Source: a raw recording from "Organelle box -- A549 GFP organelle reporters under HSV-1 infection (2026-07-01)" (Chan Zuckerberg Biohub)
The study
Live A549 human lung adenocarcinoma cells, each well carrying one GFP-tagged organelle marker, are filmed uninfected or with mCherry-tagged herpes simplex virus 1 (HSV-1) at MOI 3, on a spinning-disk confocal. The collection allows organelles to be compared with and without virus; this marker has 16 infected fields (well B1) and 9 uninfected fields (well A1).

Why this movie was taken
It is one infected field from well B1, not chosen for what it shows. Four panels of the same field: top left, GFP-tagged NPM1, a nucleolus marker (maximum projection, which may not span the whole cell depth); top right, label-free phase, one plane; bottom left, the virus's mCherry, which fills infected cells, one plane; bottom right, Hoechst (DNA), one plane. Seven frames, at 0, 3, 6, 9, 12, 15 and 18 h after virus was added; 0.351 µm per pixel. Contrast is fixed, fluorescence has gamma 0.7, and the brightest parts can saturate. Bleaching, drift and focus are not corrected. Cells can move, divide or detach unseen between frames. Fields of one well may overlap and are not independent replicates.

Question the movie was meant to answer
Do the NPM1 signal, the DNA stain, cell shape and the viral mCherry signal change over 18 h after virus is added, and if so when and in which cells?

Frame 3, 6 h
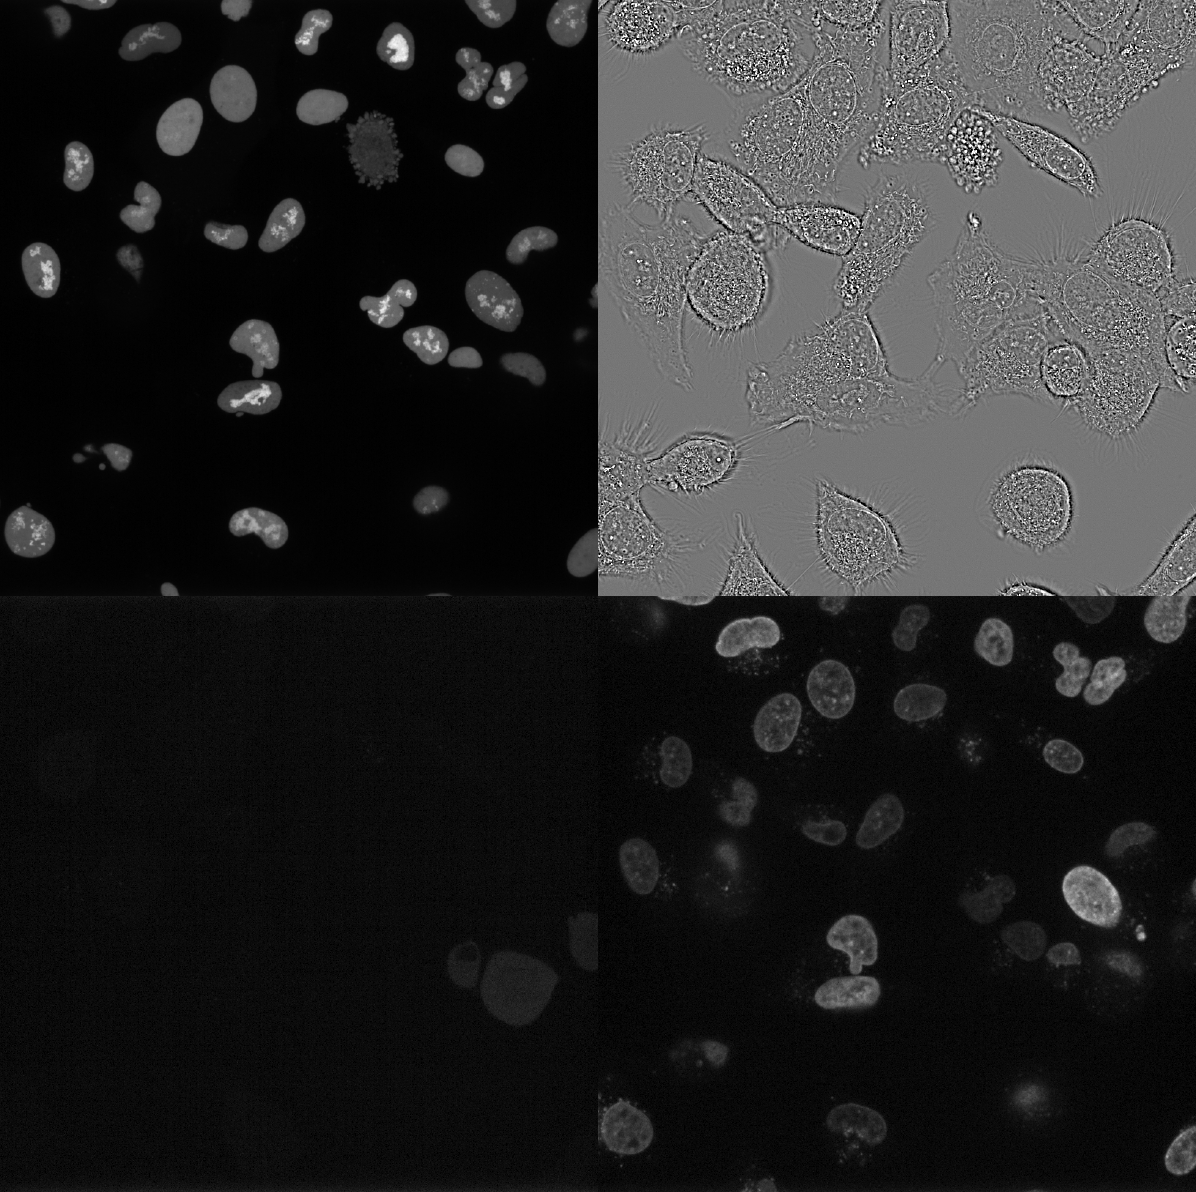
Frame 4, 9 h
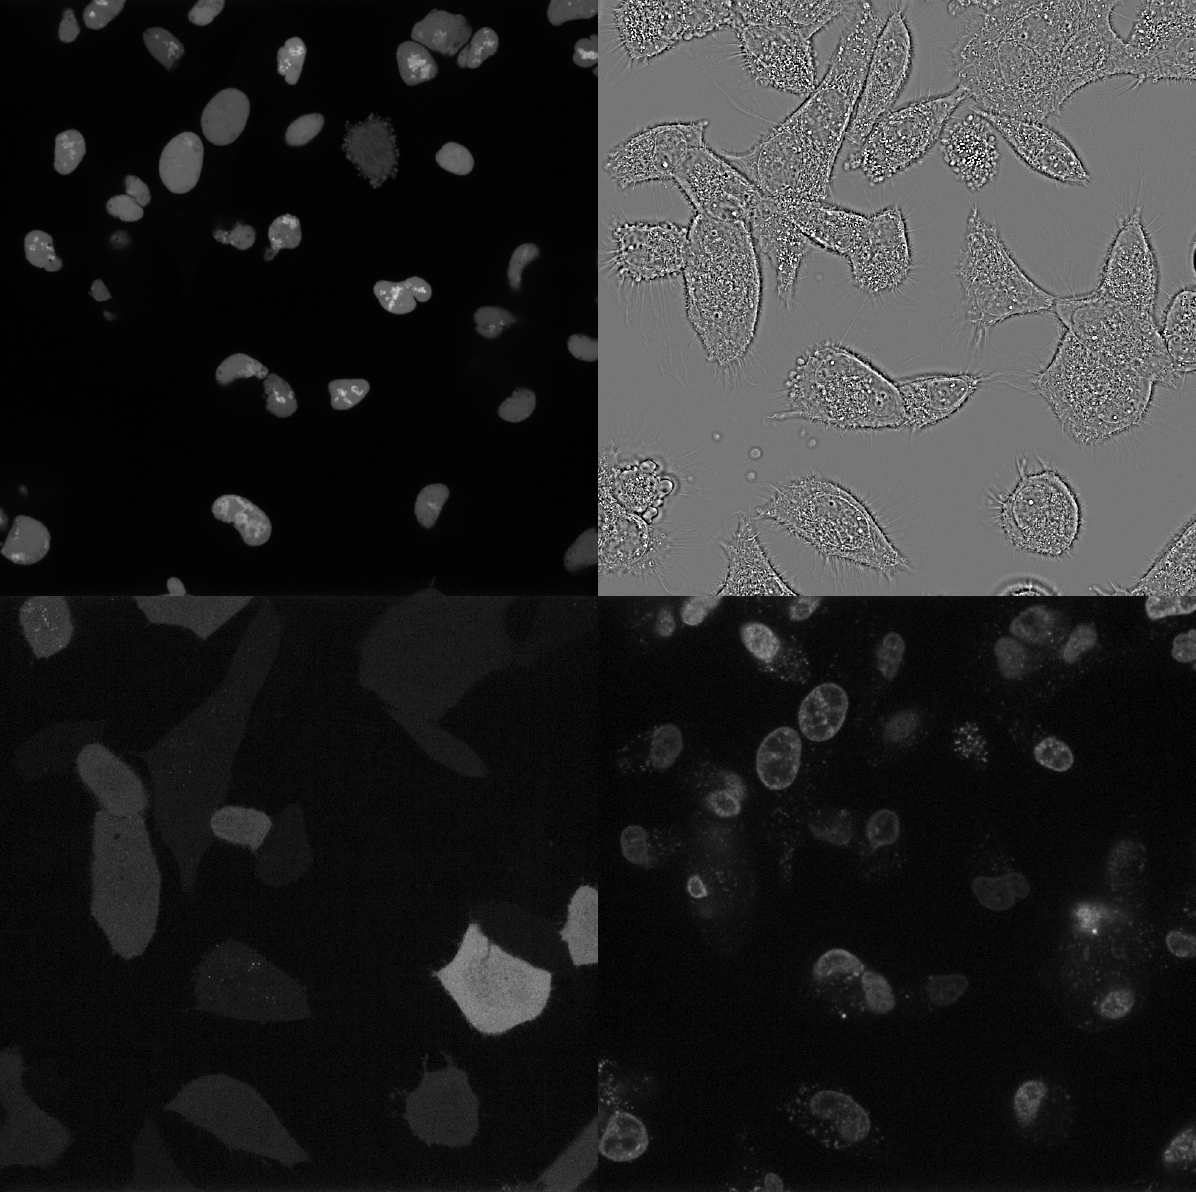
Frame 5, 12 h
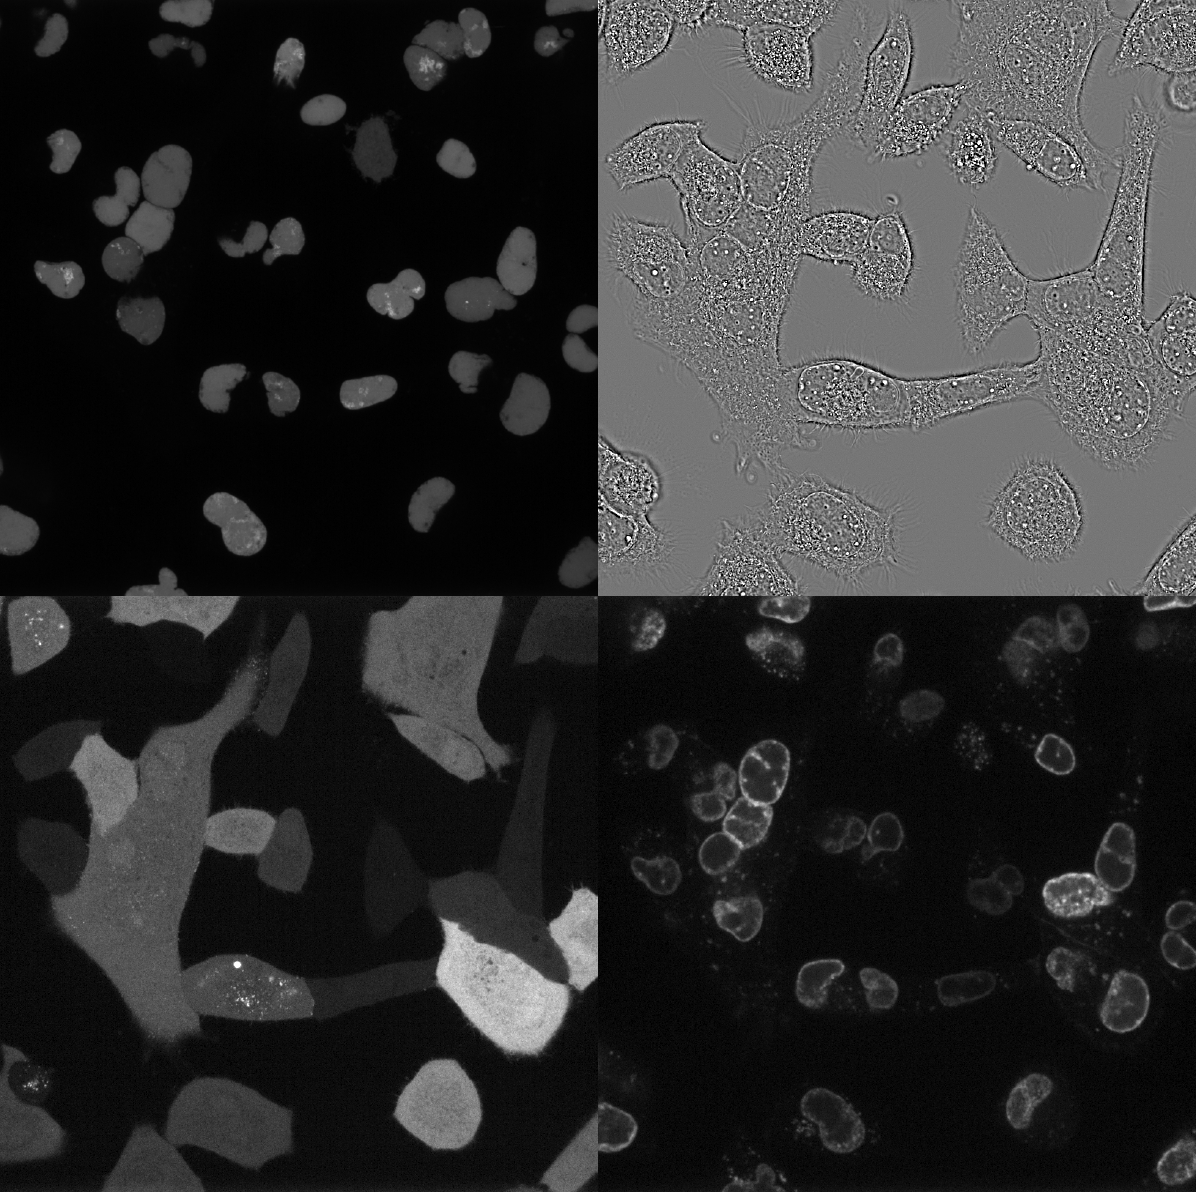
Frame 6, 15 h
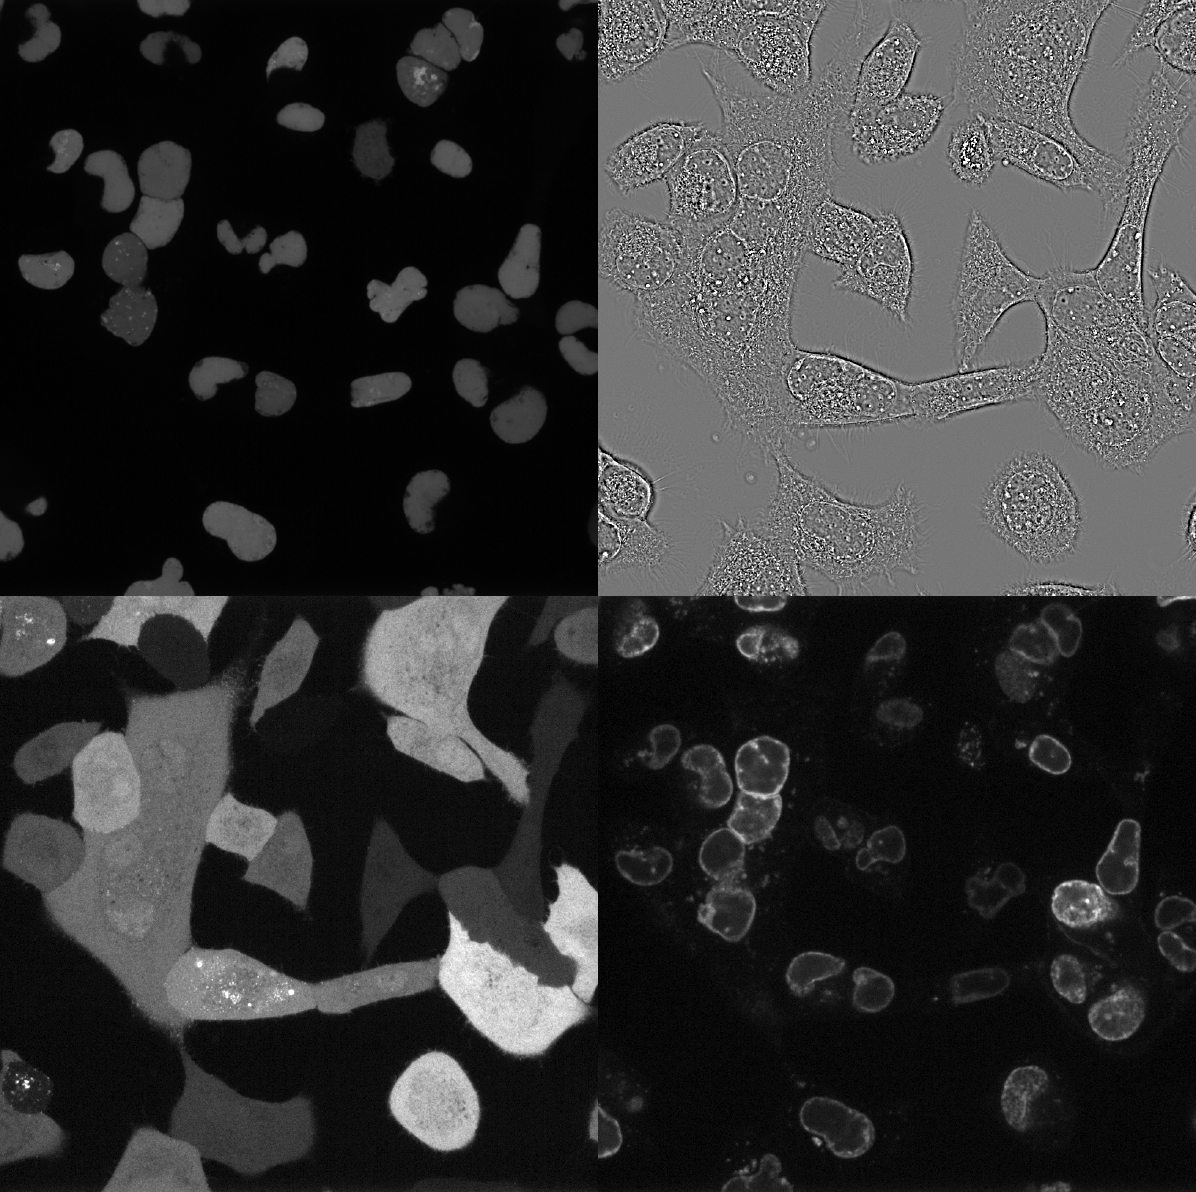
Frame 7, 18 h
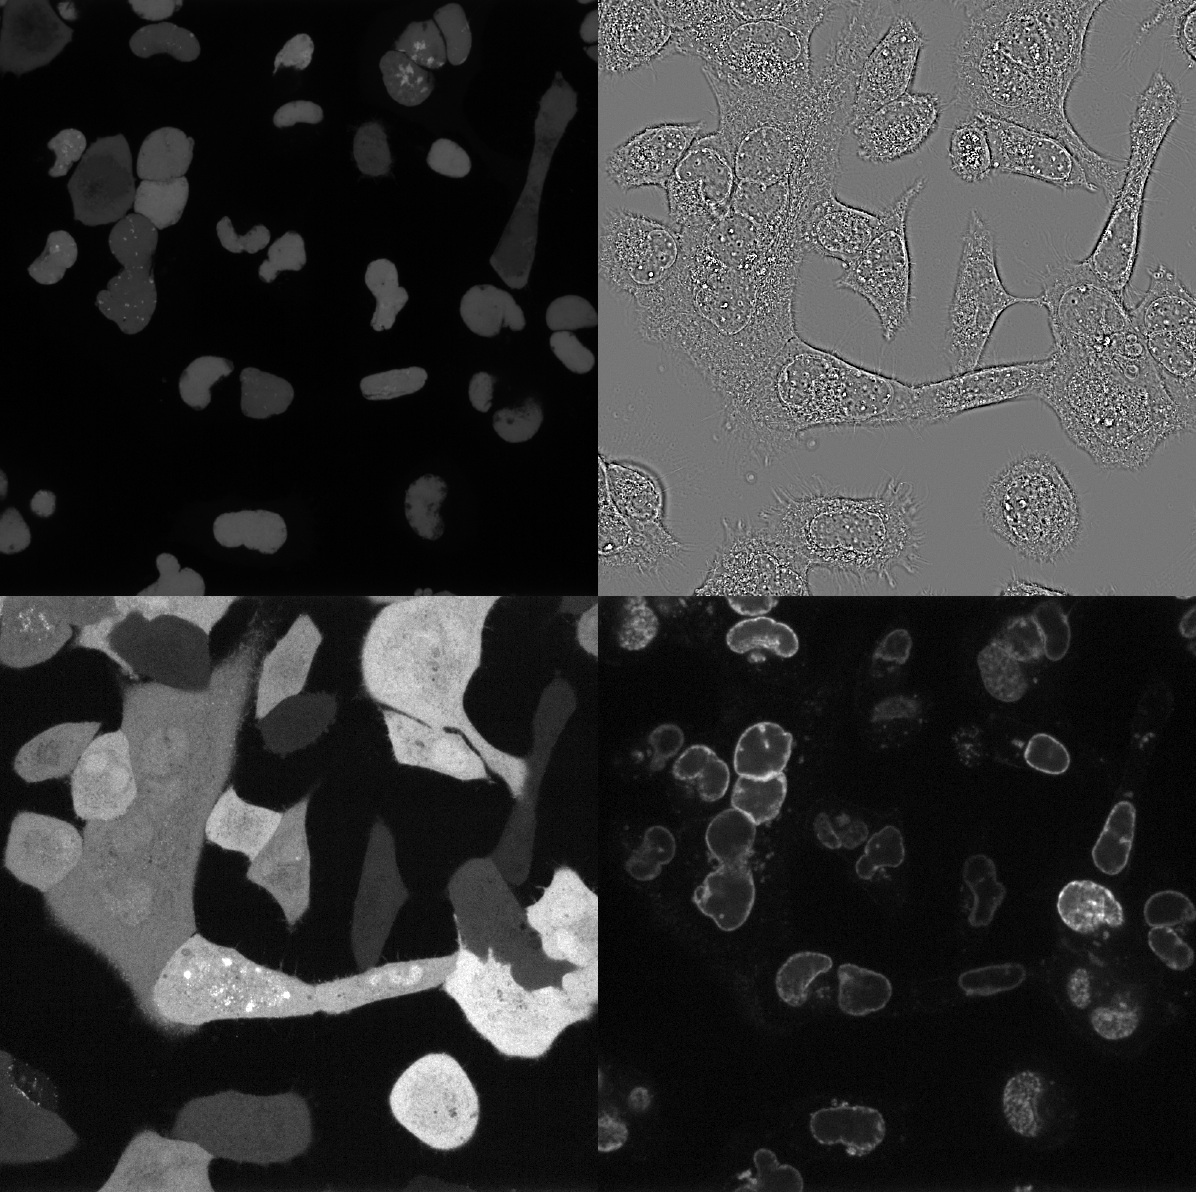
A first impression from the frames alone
NPM1 escapes from nuclei into whole cells while mCherry stays inside. In the frames, NPM1 is nuclear at 15 h but fills these cells at 18 h. Hoechst still outlines each nucleus and no condensed chromosomes are seen, so mitosis is unlikely. The slender cell has weak mCherry, so loss of confinement does not simply follow reporter level. Nuclear-envelope or pore failure ahead of plasma-membrane failure is inferred; altered NPM1 transport is the alternative. The change is complete within one 3 h interval, which suggests a switch-like event in each cell rather than slow leakage.

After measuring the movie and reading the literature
Late in herpes infection, nuclear NPM1 floods cells
In all four infected fields examined (one well), a minority of herpes-infected cells, 24 or so by 18 hours, had the normally nuclear protein NPM1 spread through the whole cell while the DNA still outlined the nucleus; why this happens was not tested.

What could not be tested comes first: no channel reports the nuclear envelope, transport or cleavage of the tag, and all infected fields come from one well. The cause is therefore inferred.

NPM1 is a nucleolar protein that herpes simplex virus is known to disperse from nucleoli (PMC3019417). The first reader noticed a later step: at 18 h NPM1 fills three whole cells. That is seen in 3 of 3 named cells, with clean before-and-after ratios in 2. In the slender cell the nucleus falls from 208 to 55 linear units while cytoplasm rises from 2-3 to 65-84. Hoechst keeps an interphase outline in all three. Projection can bias the ratio but cannot make cytoplasm rise about thirtyfold, and bleed-through is at most about one unit.

It repeats in 3 of 3 other infected fields, with about 3, 4, 9 and 8 cells in the four fields at 18 h. Most appear from 12 h, though one rounded B1_14 cell is hazy at 6-9 h. Controls are not empty: up to three whole-cell objects per frame, which were mitotic or early daughters where inspected, apart from one mild interphase case and one unclassified round cell. The distinctive feature is an interphase outline with the nucleus no brighter than cytoplasm, not seen in 2 of 2 control fields.

The interpretation is partly supported. mCherry held or rose in 10 of 12 followed cells, so NPM1 usually escapes before plasma-membrane failure; it fell in two. "Complete within one 3 h interval" is too strong: the slender cell is faintly hazy at 15 h, and three other cells passed through a hazy stage, while two did not.

Envelope or pore leakage leads at about 45%, supported by electron microscopy of pore and envelope damage in HSV-1 infection (PMC6584977). Evidence against simple leakage: 10 of 10 usable cells reached nucleus-to-cytoplasm ratios of 0.57-0.92 at some frame, where passive mixing predicts about 1, although mCherry itself ranged 0.9-1.4. Two two-nucleus cells lost NPM1 from both nuclei between 15 and 18 h, suggesting a cell-wide cause, but in one of them only one nucleus fell between 12 and 15 h. Low prior exchange rests on one fused cell, and another cluster's dim nucleus brightened. Altered transport or retention stays at about 30%; NPM1 binds viral US11 (PMC4704560).

The record has no paper. I found nucleolar dispersal and envelope damage in print, not this live view, but key older papers could not be opened. It is a new case of a known kind. An inert nuclear protein with a lamin marker, imaged every few minutes in several wells, would decide.

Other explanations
1. Altered transport or cytoplasmic retention of NPM1: about 30%. For: nucleus at or below cytoplasm; NPM1 has export signals and binds US11 (PMC4704560). Against: nothing specific measured. Needs an inert nuclear protein; cannot be run.
2. Cleavage freeing a GFP fragment: about 12%. For: even fill. Against: a free fragment should resemble mCherry's ratio (0.9-1.4), but imaging modes differ and about 3 cells overlap. Not excluded.
3. Early cell death as the cause, with or without later membrane failure: about 8%. For: rounding in several cells and mCherry loss in 2 of 12. Against: mCherry kept in 10 of 12; the B1_14 stellate cell persists 12-18 h.
4. Mitosis or failed mitosis: about 3%. Against: interphase Hoechst outline before and after in tracked cells; condensed plates are obvious in controls.
5. Artefact: about 2%. A maximum projection could shift N/C (cytoplasm above and below the nucleus, missing depth, excluded volume) and focus could alter the single-plane Hoechst, but neither makes cytoplasm rise from 2-3 to 65-87 in the same cell. Bleed-through is too small; 3 h sampling could hide steps between frames.

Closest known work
Nearest: PMC6584977 (opened, passages): HSV-1 dilates nuclear pores and impairs the envelope, helped by Us3, in Vero cells, with nuclear material protruding into cytoplasm at 12 h. Same late barrier damage; differs in EM/fixed super-resolution, no NPM1, no live single-cell timing. It cites Maric 2014 and Klupp 2011, not opened.
PMC3019417 (opened, full short abstract): HSV-1 UL24 redistributes B23/NPM1, and nucleolin throughout the nucleus; same protein and virus; whole-cell NPM1 not described.
PMC4704560 (opened, passages): NPM1 binds HSV-1 US11; NPM1 exit in infection not tested.
PMC10535440 (opened, passages): UL24 and B23 background.
PMC9412354 (opened, passages): KSHV disperses NPM1; its references list adenovirus protein V moving B23 to cytoplasm (Matthews 2001, not opened).
PMC7575006 (search abstract only): circovirus moves NPM1 to nucleoplasm and cytoplasm.
Left as new, within what I searched: live single-cell sight of NPM1 filling HSV-1-infected A549 cells with the nuclear DNA outline kept. Key older HSV nucleolus and nuclear-pore papers were not available to open, so absence from print is not established.

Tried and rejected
- Automated N/C from Hoechst segmentation missed most converted cells, including the known main-movie cases; its zeros are not used.
- Two dark nuclei in a fused B1_7 cell are not counted as loss: one was already dim at 3-6 h, the other dim when first seen in the chain at 9 h.
- Bleed-through as source of the haze: rejected as the main source.
- Mitosis: rejected for tracked cells by comparison with condensed plates in controls.
- Strict two-nucleus synchrony: weakened by B1_3, 12-15 h.
- B1_7 top cell at 12 h: discs fell on a neighbour or missed a nucleus; not used for synchrony.
- Dependence on mCherry level was not modelled; converted cells at 18 h span about 70-730 and many bright cells are unconverted.

